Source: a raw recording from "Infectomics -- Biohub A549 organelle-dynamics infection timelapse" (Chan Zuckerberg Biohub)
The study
The archive films live A549 human lung adenocarcinoma cells carrying fluorescent reporters, with or without virus, on Mantis, a combined label-free and light-sheet microscope. With this marker there are 45 Zika fields (MOI 5, five wells) and 9 uninfected fields (one well).

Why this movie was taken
It is one field of this systematic collection, made to follow organelles during infection, and was not chosen for what it shows. Zika virus, MOI 5. Left: fluorescence, green = SEC61B (endoplasmic reticulum), magenta = pAL17 (viral infection reporter). From general knowledge, not the record, such sensors are anchored in the ER and move into the nucleus once cut by the viral protease. Right: label-free phase of the same field, one plane. 57 frames, 30 min apart, 5 to 33 h after infection (taking the archive's hours post perturbation as the first frame); 0.260 µm per pixel. Frame 9 is empty (black). Fluorescence is a projection that may not span the whole cell depth, shown at gamma 0.7 with fixed contrast; the brightest parts can saturate. Bleaching, drift and focus are uncorrected. Fields of one well can overlap.

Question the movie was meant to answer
Do the ER marker, the infection reporter and the cells' shape change over this period, and if so, when and in which cells?

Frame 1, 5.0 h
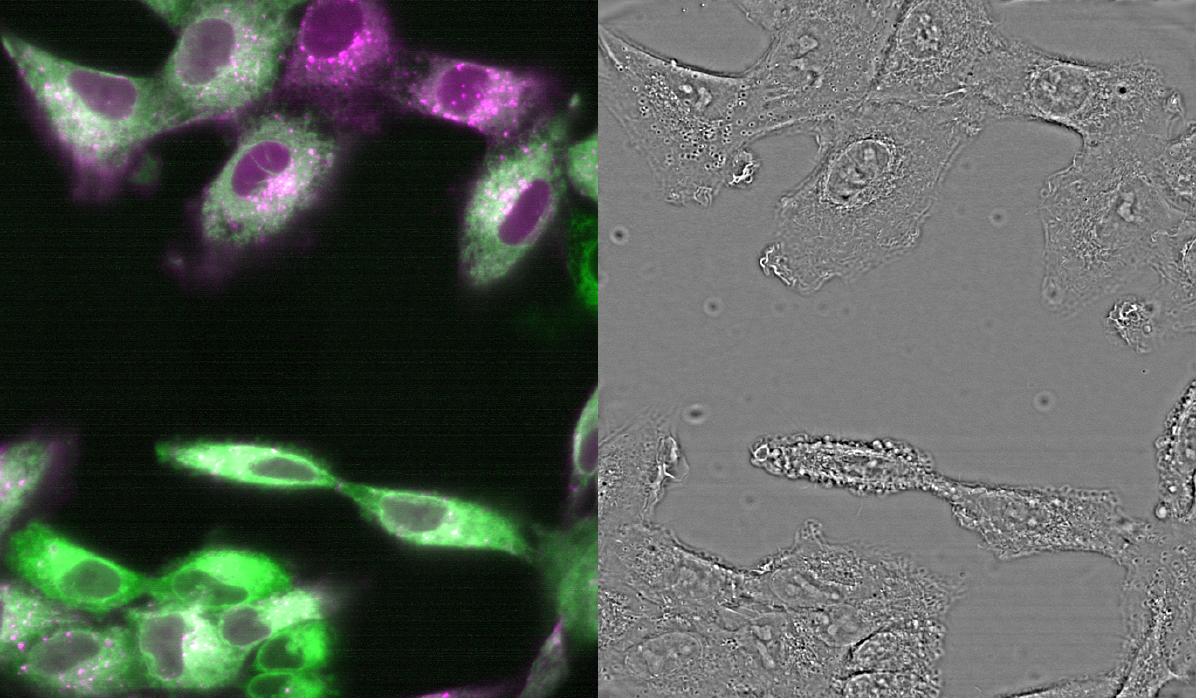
These A549 lung epithelial cells carry SEC61B, part of the ER's protein-conducting channel, so its signal maps the organelle Zika depends on. In flavivirus infection generally, the viral genome is translated at the ER into one polyprotein, which host enzymes and the viral NS2B-NS3 protease cut apart; replication then remodels those same membranes. pAL17 probably reports that protease by releasing a fluorescent fragment into the nucleus, so the experiment asks when each cell becomes productively infected and what its ER and shape do next.

At 5 h the ER looks largely intact. SEC61B fills the cytoplasm, is densest beside the nucleus and outlines nuclear envelopes; in one upper cell a fine line crosses the nucleus, probably an envelope fold. Expression varies widely between cells. pAL17 lies in the cytoplasm and in bright puncta, perhaps lysosomes or reporter aggregates. Several upper nuclei already carry pAL17, clearest where SEC61B is weak, but uninfected cells filmed alongside show the same puncta and similar nuclear levels at this hour, so this is probably baseline leakage or out-of-focus cytoplasm; cleavage should show as a rise above it.

Most cells are flat and attached, with visible nucleoli. One narrow cell has a rough, beaded surface and joins its neighbour by a thin bridge, so it may be retracting or recently divided; beaded cells also occur without virus. Infection cannot yet be assigned to individual cells.

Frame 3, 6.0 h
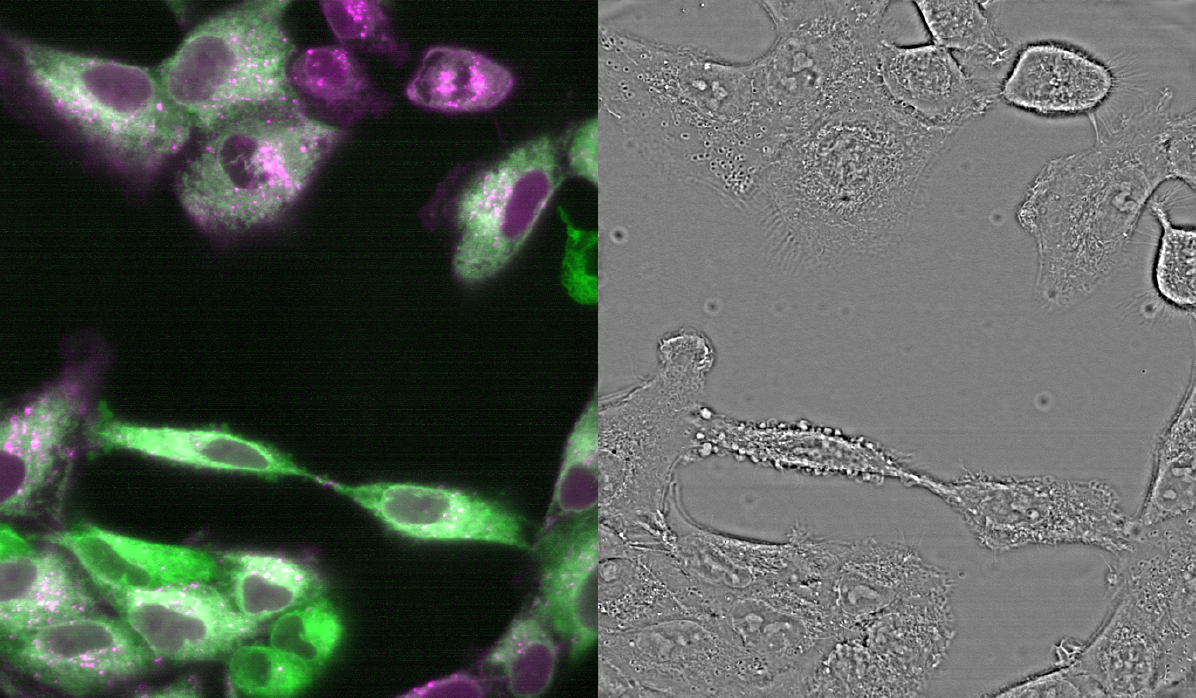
Cell division, rather than obvious viral damage, dominates this hour. The strongly pAL17-positive cell at the top rounds up by 5.5 h, and two smaller cells occupy its place by 6 h, so it has almost certainly divided. Its neighbour then rounds up, leaving fine retraction fibres; pAL17 lies on both sides of a dark central zone, consistent with condensed chromosomes excluding the reporter. A third cell at the right edge also rounds up, probably for mitosis.

Just below the divided cell, another cell's nucleus loses its clear phase outline, and SEC61B-positive strands cross a darker nuclear area. It may be entering mitosis, though envelope folding or focus could contribute. When the envelope opens, nuclear and cytoplasmic pAL17 mix, so redistribution in these cells cannot be read as cleavage.

The bridge between the paired cells thins, favouring late cytokinesis over simple retraction, while the beaded cell reaches its neighbour. Elsewhere the ER stays similar, with no general nuclear pAL17 rise.

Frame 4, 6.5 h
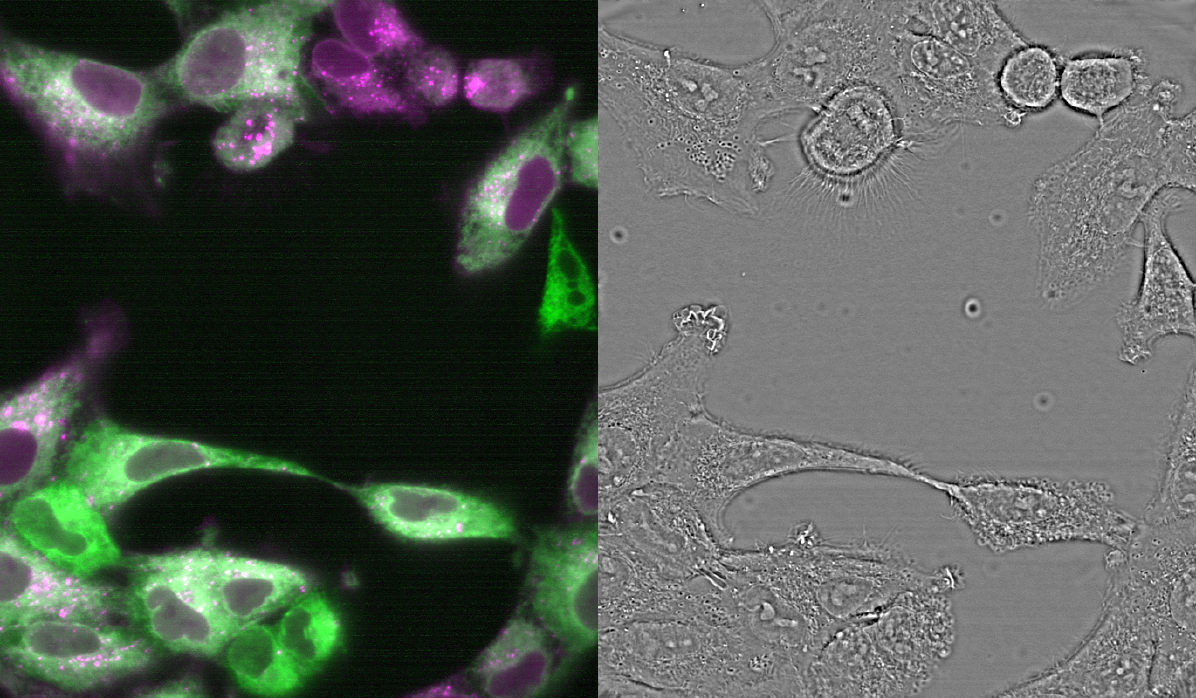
Mitosis continues to drive the largest changes. The cell whose nucleus was losing its outline has now rounded up, anchored by a fringe of retraction fibres; SEC61B and clustered pAL17 puncta fill its compact body with no clear nuclear void. This supports the earlier reading of mitotic entry, with the crossing strands probably early envelope remodelling. Beside it, the rounded pAL17-rich cell has become two round daughters, while the earlier pair has flattened and shows distinct nuclei again. Nuclear pAL17 in these daughters could have been trapped as envelopes reformed.

The right-edge cell has flattened into a triangle with no division visible, so my mitotic reading of it is weakened; it may be a respreading daughter or have contracted only briefly.

The beaded cell has smoothed and spread onto its neighbour, probably absorbing surface blebs as it re-adheres, which argues against progressive injury. Its thin bridge persists. Elsewhere neither ER organisation nor nuclear pAL17 shows a clear infection-linked change.

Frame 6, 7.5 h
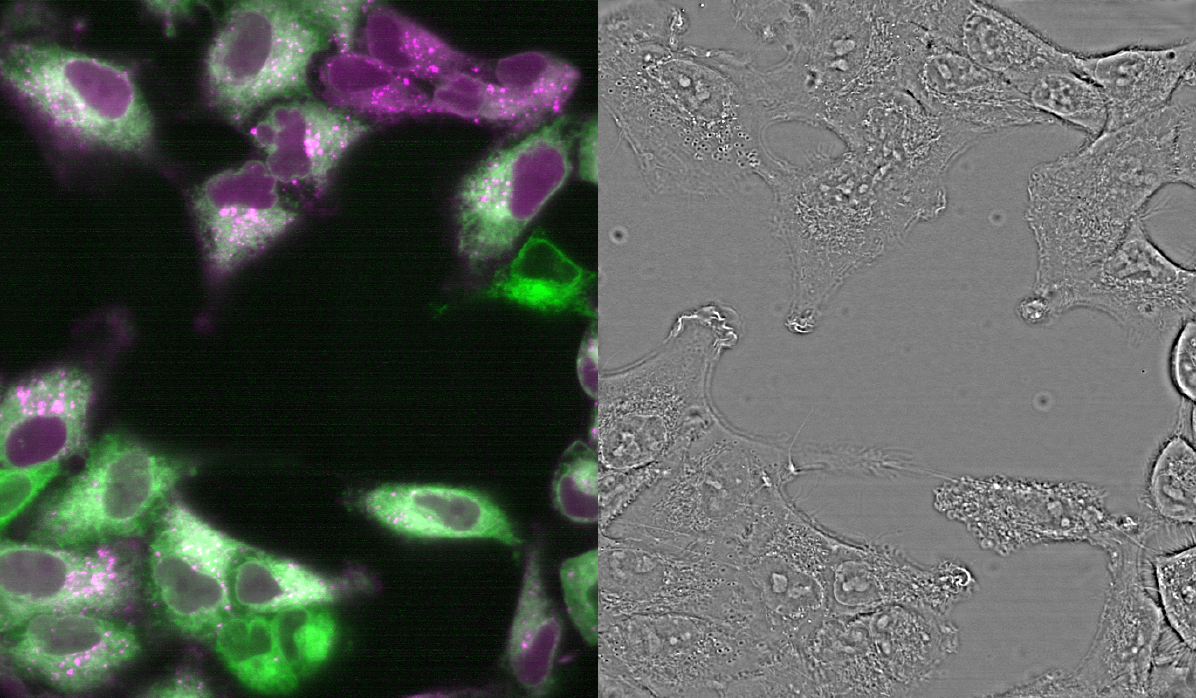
The rounded mitotic cell completes division, and its daughters rapidly rebuild their interphase organisation. By 7.0 h two cells sit where there was one; by 7.5 h both have spread, the lower one sending a pointed protrusion into open space. SEC61B again fills their cytoplasm around lobed nuclei that carry pAL17. This nuclear pool follows mitotic mixing, so it is not good evidence of viral cleavage; the lobing probably reflects recent envelope reassembly, though unequal chromosome segregation is possible. The neighbouring pAL17-rich daughters have also flattened.

The bridge between the paired cells fails quickly: by 7.0 h the left cell, the one that had been beaded, has drawn its ER-filled tail back, stays smooth and spread, and its nucleus has turned upright, leaving fine residual fibres. Late abscission or tail release under tension would both fit. Its right-hand partner, only finely rough before, is now coarsely beaded, so the roughness has appeared in the sister as its tether is lost; surface folding during contraction would explain this, and it does not establish infection damage.

At the right edge, several cells become compact with sharp phase borders by 7.5 h, suggesting contraction. Non-dividing cells show no clear nuclear pAL17 rise.

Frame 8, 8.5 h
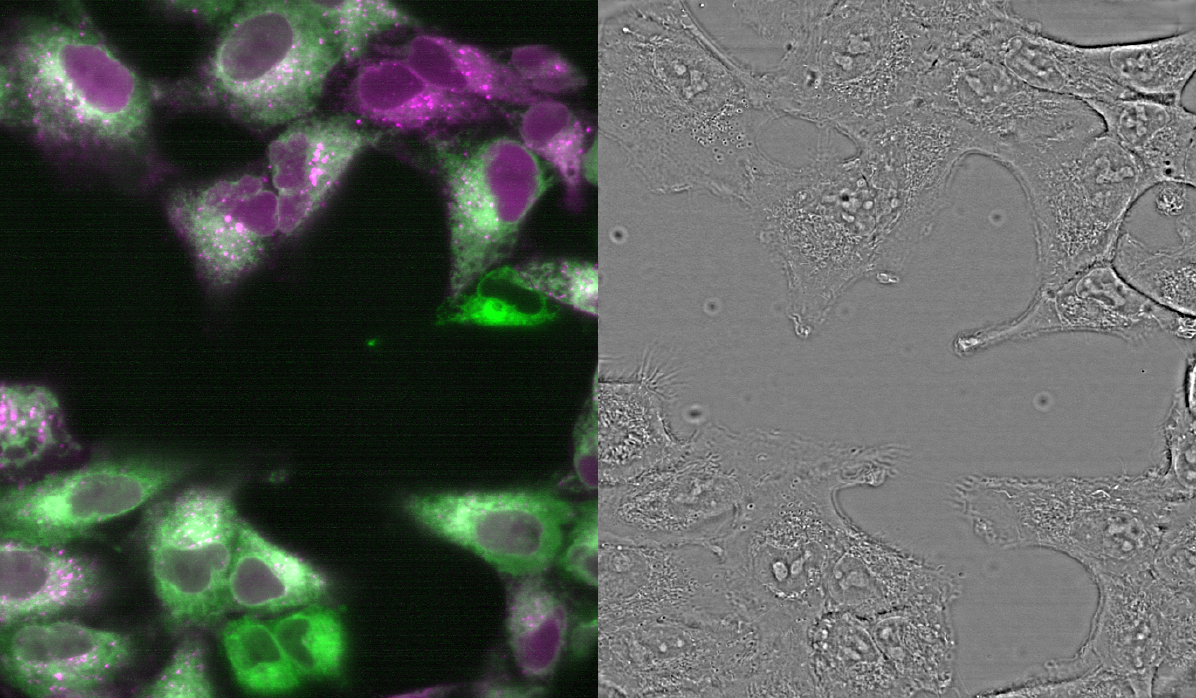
Migration and adhesion turnover dominate over division, while the first sign of viral protease activity appears quietly in two upper cells. The pAL17-rich cell at the left edge loses its long ruffled protrusion within half an hour, leaving retraction fibres, then draws its body back. By 8.5 h SEC61B strands thread between coarse pAL17 puncta and its pAL17-filled nucleus is no longer visible; it may be entering mitosis, or the nucleus may simply have left the field. Meanwhile, the strongly SEC61B-positive cell on the right stretches a thin process into the gap, its nucleus flattening along the cell.

The beaded right-hand partner spreads into a broad lamella with a rounder nucleus and visible nucleoli, and several compact right-edge cells flatten too. Both changes therefore look like reversible contraction rather than cell death.

The recent daughters' nuclei come to abut but stay deeply lobed, so the defect outlasts early envelope reassembly and makes missegregation more plausible. In the upper-left cell and the large cell right of the upper gap, neither of which has divided, nuclear pAL17 climbs from about half the level of the surrounding ER-rich cytoplasm at 5 h to roughly equal it. Followed nuclei in uninfected cells do not climb like this, so cleavage is the likely cause; a similar ER-anchored reporter began entering nuclei about 8 h after dengue infection (PMC9640912). Their ER is not yet obviously reorganised.

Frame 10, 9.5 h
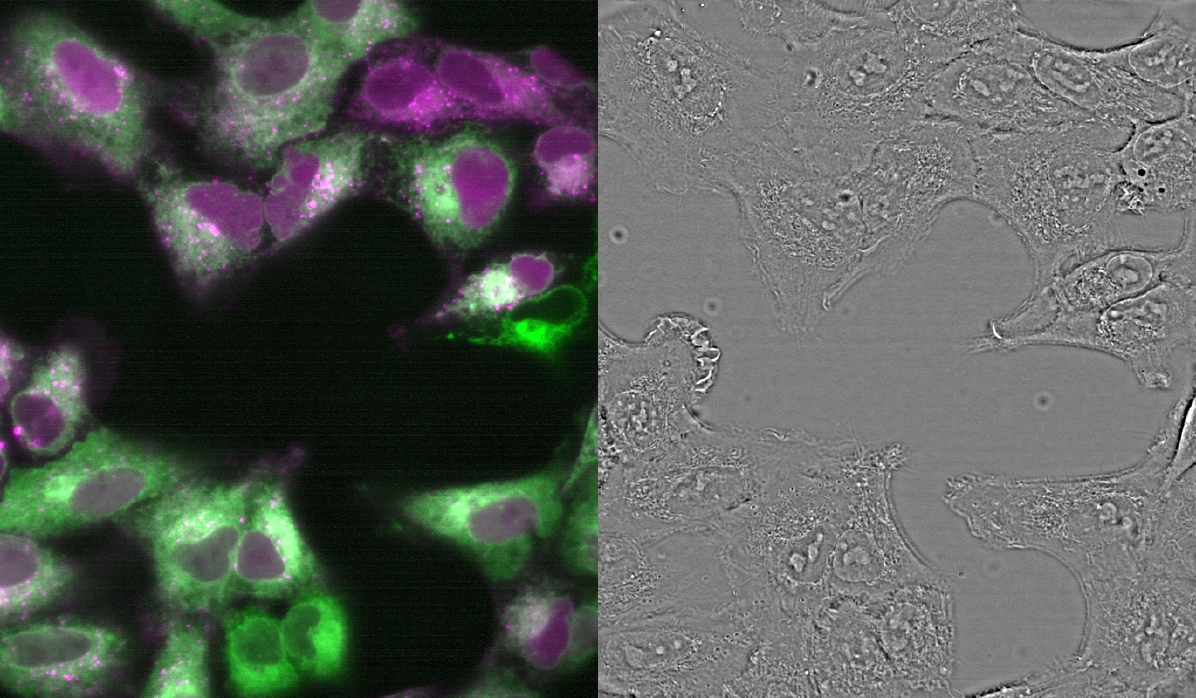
Migration and respreading continue, but an infection signal now stands out in cells that have not divided. The upper-left cell's nucleus has become brighter in pAL17 than its own cytoplasm, and the large cell right of the upper gap follows, its SEC61B gathering to one side of the nucleus. Neither has passed through mitosis, so cleavage followed by import explains the gain best. The lower-left cell also concentrates SEC61B in a bright patch beside its nucleus, before its nuclear pAL17 has clearly risen.

The strongly SEC61B-positive cell has drawn back the tip of its ER-containing process and shifted its nucleus back, while a pAL17-positive neighbour has moved alongside, its ER gathered tightly behind a pointed front. That neighbour's pAL17-filled nucleus has come into view as the cell moved inward from the field edge, so it is not evidence of new cleavage.

The left-edge cell spreads again, pushing out a rounded, ruffled lamella that probably reflects renewed actin assembly. A round pAL17-positive nucleus now lies there, with more pAL17 at the border. Division and respreading would fit, but so would cells moving back into view; the missing time point leaves this open.

The lower recent daughter retracts its pointed protrusion. Both daughters' nuclei stay lobed, and the upper one has a small, rounded, micronucleus-like body, which strengthens missegregation without proving it.

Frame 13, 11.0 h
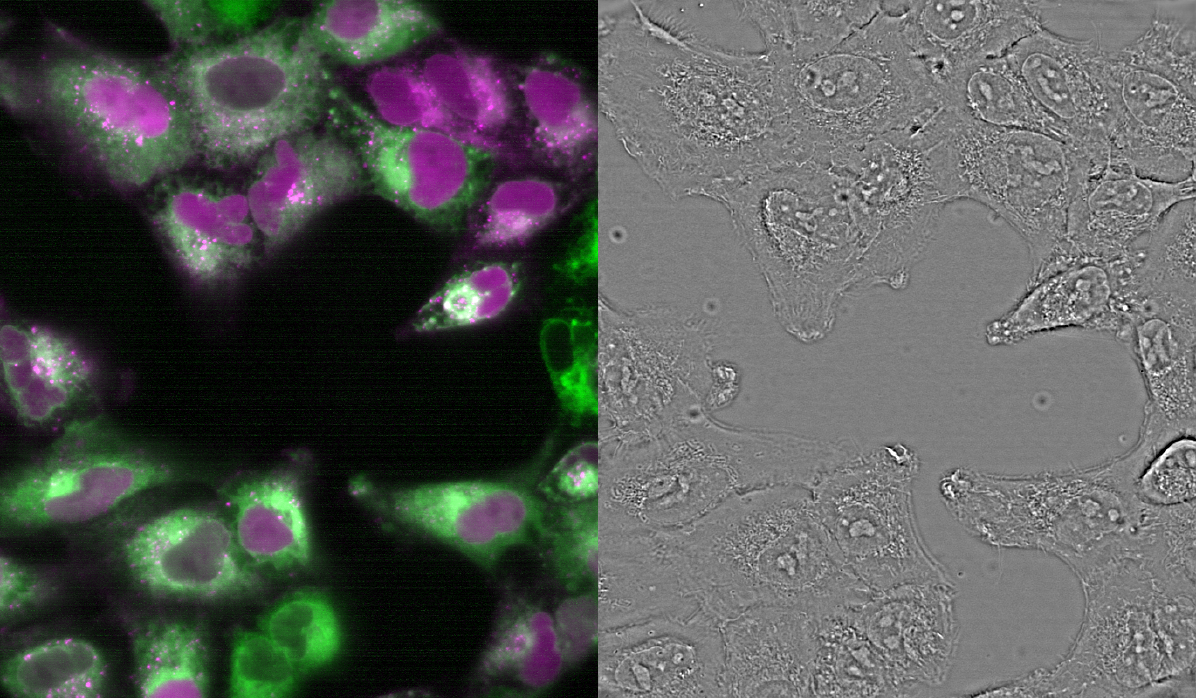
Infection-linked ER remodelling now has two good candidates, and nuclear pAL17 keeps rising without division. In the pAL17-positive cell at the right of the gap, SEC61B condenses progressively into a dense mass beside the nucleus, with coarse puncta around it. By 11.0 h the mass encloses a pAL17-containing centre, and the nucleus has become kidney-shaped against it. In the spread lower-left cell, the bright SEC61B patch tightens into a compact body that begins to indent the nucleus. Other Zika-infected cells concentrate ER carrying viral proteins and RNA beside the nucleus (PMC10754076), so both fit. The first cell also spreads into a triangle and narrows again while its strongly SEC61B-positive neighbour moves away, so contraction could contribute there; the lower-left cell stays flat, which makes crowding a weaker explanation. A lower-right cell has a notched nucleus, but most cells keep a distributed ER.

Nuclear pAL17 has now risen more than half above its 5 h level in the large nucleus above and in one near the lower edge of the gap, and has roughly doubled in the upper-left cell, whose ER is still distributed. Reporter cleavage and ER compaction therefore need not appear in a fixed order.

Both recent daughters' nuclei become more deeply lobed and pull apart. The left-edge cell loses its ruffled lamella, and its nucleus also appears fragmented or lobed, which could follow faulty division.

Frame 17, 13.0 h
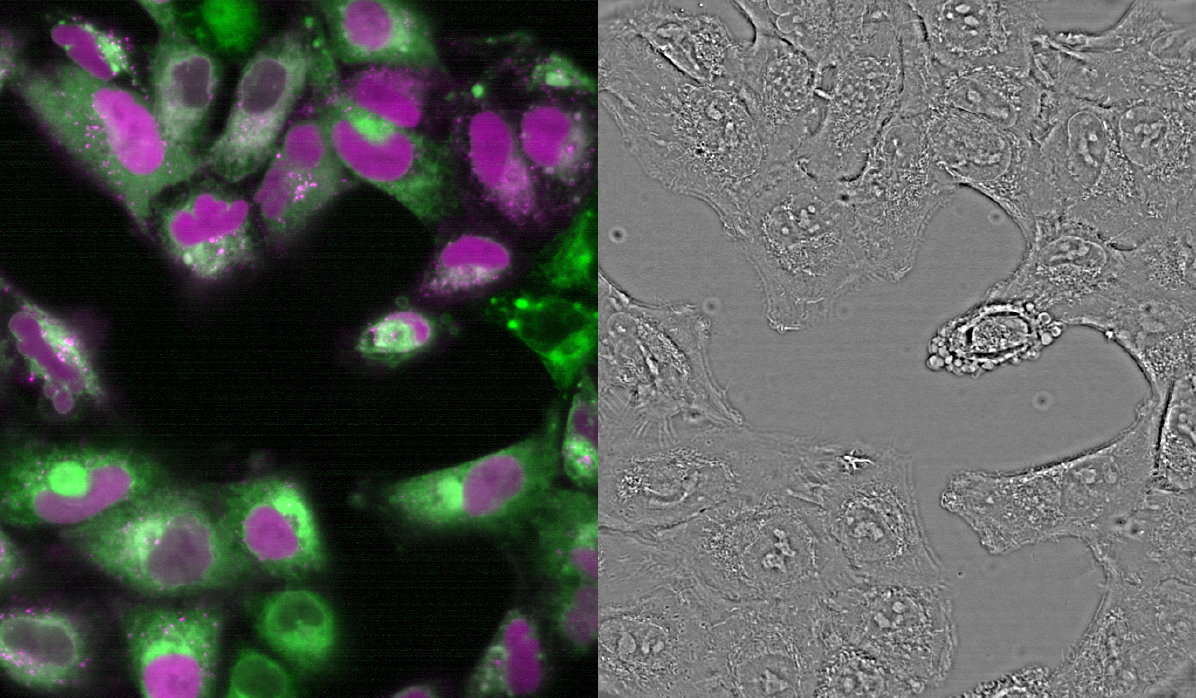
Juxtanuclear ER remodelling spreads to more cells, making a link to infection stronger. In the lower-left cell, the SEC61B body becomes round and presses deeply into the nucleus; the cell right of the lower gap forms a smaller one by 12.5–13.0 h. In the large cell bordering the upper gap, the nucleus gradually curves around its ER mass. These are probably membranes gathering for viral replication. SEC61B overexpression could in principle make such bodies, but equally bright uninfected cells keep a distributed ER. Nuclear shape alone is a poorer sign, because lobed nuclei are common without virus. The upper-left cell shows the two responses apart: its nucleus is now very rich in pAL17, while its ER remains spread.

The first candidate detaches and shrinks: its ER mass squeezes the nucleus into a crescent, and vigorous blebbing starts by 12.5 h. ER-containing blebs surround it at 13.0 h. This could be the start of death or a burst of cortical contraction, and the loss of beading in other cells here shows that surface roughness can reverse.

A large upper cell rounds at 12.5 h and has become two daughters by 13.0 h, both with pAL17-poor nuclei. Mitosis therefore need not load nuclei with reporter, which weakens my earlier mitotic-trapping explanation and makes cleavage before division more plausible in the pAL17-rich daughters.

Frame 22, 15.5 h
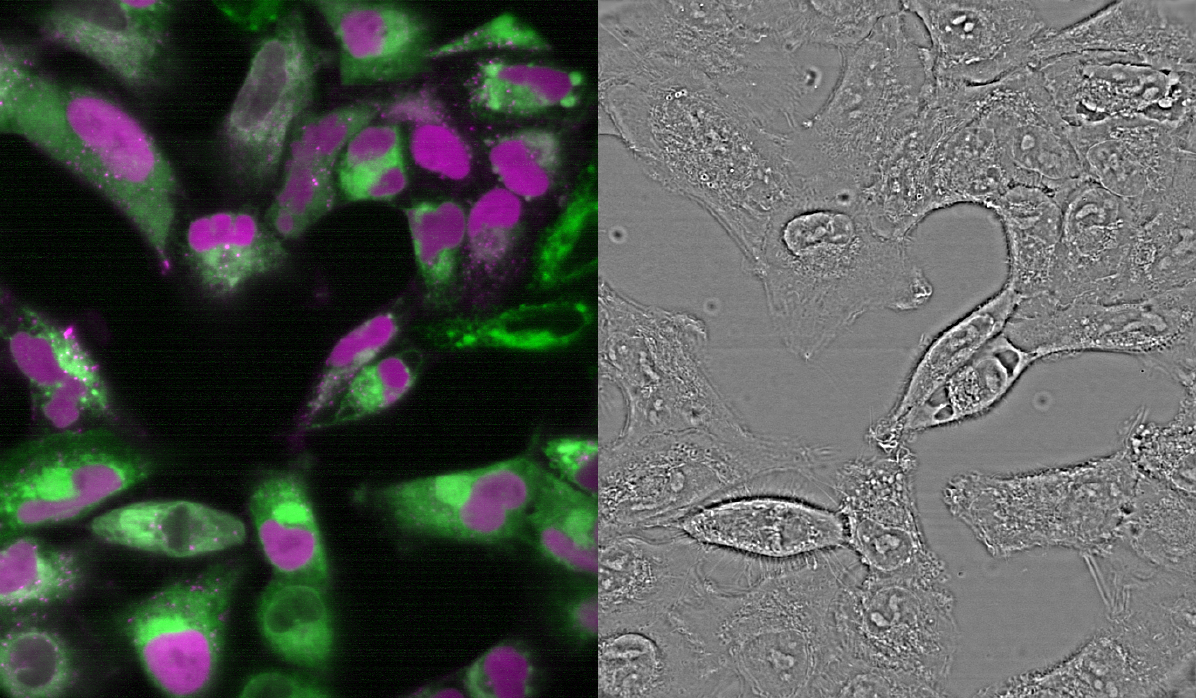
Cells with remodelled ER can still divide. The large cell bordering the upper gap, its pAL17-rich nucleus curved around an ER mass, contracts by 14.0 h; the mass disperses and pAL17 fills the cytoplasm around a dark zone, probably excluded by chromosomes. Two daughters appear by 14.5 h, and within an hour pAL17 is nuclear again while SEC61B regathers beside the nuclei. Such rapid return suggests re-import of already released reporter. One daughter's nucleus is split around the ER and the other's is lobed, pointing to faulty segregation or envelope reassembly, possibly because ER membranes interfere.

The blebbing cell survives: it loses its blebs by 13.5 h and elongates. Clear vacuoles now occupy its ends, outlined by SEC61B in places, so they may be swollen ER, as described in other Zika-infected cells (PMC7508361).

Below, a cell whose nucleus had gained a little pAL17 enters mitosis, with a probable metaphase plate. The cell right of the lower gap acquires a notched nucleus, whereas some neighbours remain pAL17-poor, so progression is unsynchronised.

